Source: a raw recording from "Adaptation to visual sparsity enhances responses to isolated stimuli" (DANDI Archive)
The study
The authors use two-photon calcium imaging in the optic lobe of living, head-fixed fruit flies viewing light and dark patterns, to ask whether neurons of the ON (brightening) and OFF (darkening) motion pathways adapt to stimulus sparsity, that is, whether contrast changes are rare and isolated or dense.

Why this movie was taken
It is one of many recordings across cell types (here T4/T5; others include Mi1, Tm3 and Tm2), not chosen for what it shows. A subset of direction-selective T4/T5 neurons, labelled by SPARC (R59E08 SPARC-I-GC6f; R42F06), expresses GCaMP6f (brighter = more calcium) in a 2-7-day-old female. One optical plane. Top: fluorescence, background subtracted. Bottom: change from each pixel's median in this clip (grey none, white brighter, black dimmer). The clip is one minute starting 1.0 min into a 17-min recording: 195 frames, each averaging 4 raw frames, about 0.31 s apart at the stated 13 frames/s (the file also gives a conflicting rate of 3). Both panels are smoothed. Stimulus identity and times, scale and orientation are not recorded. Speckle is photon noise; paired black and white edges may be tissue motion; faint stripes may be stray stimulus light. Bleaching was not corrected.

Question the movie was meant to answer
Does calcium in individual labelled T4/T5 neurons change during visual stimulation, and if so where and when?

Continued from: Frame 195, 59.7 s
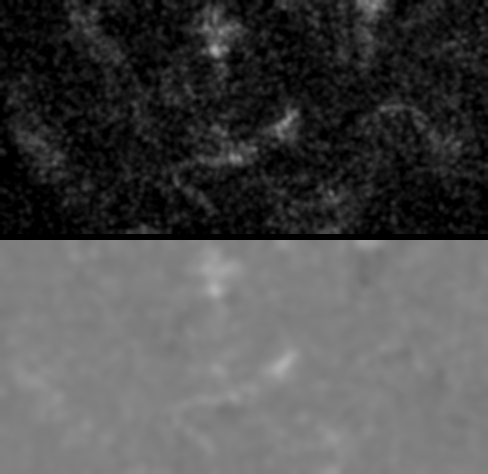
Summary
T4 and T5 cells compute the direction of moving bright and dark edges, respectively. Depolarisation admits calcium, which GCaMP6f reports. Most labelled processes stayed dim to 9 s. A beaded process, a central cluster and an arched strand rose in turn at 9.5-10.8 s, and weak local signals followed at 15-18 s. From 18.2 to 20.6 s calcium passed in order through an upper-edge rod, a compact central process, a branched upper-edge process and a broad process at the far side; all had largely cleared by 21.5 s. Mostly quiet followed, with weaker responses near 23 and 33 s. The cluster of 10.2 s, not the compact process, stayed raised at 39-42.5 s. From 43 to 46.5 s a central beaded process, its linking neighbours and a lumpy upper-edge process cycled about once a second, after which the beaded process alone stayed high to 49.5 s. From 51.4 to 55 s the branched, compact and broad processes of 20 s cycled at a similar rate. The branched process flared again at 59.1 s.

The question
Largely yes for whether, where and when; not for what drove it. Calcium very probably changes in individual T4/T5 processes. The best evidence is at 19.7-20.6 s, when the compact and branched processes, already faintly visible, brightened and cleared in place at different moments. The 10 s sequence, the cluster at 39-42.5 s, the beaded process at 47-49.5 s and the two cycling bouts add support. The changes are local; no frame shows the whole plane responding. In the cycling bouts the active processes change by 30-50% of their mean about once a second, while the brightest upper-edge process and arched strand change no more than in quiet periods, so whole-plane movement is an unlikely cause, though local depth changes are not excluded. At 31-33 s real sideways displacement confounds the weak signals. Without stimulus times, no response can be assigned to a stimulus, direction, ON or OFF pathway, or sparsity, so the movie says nothing about adaptation.

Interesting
1. Two sets of cells cycled at about 1 Hz in separate bouts (fits of 0.97-1.02 and 0.95-0.99 cycles per second), each with fixed delays: beaded, linking, lumpy processes in the first; compact with its neurite, branched, broad in the second. The second order repeats the single sequence of 19.7-20.6 s. A drifting pattern crossing retinotopic receptive fields is likely, and each set may share a preferred direction; periodic movement is a weaker alternative. Confidence is moderate, because only about three frames fall in each cycle and the file's frame rate conflicts. Stimulus logs, faster imaging and a calcium-insensitive red marker would test it.

2. From 39 s the pattern of activity changed near 39, 43, 47, 51, 55 and 59 s, about every 4 s. Stimulus epochs of that length, for example different directions, would explain it. Confidence is low to moderate, since this was noticed afterwards and earlier responses do not all fit it. The stimulus log, or repeats of the same sequence, would settle it.

3. The compact process cleared within about 0.6 s after 20.0 s, whereas the cluster at 39-42.5 s and the beaded process at 47-49.5 s stayed raised for 2-3 s. The cluster itself faded within about a second after 10.2 s, so input duration rather than fixed cell kinetics probably sets this. Confidence is moderate; varying motion duration while recording voltage and calcium would test it.

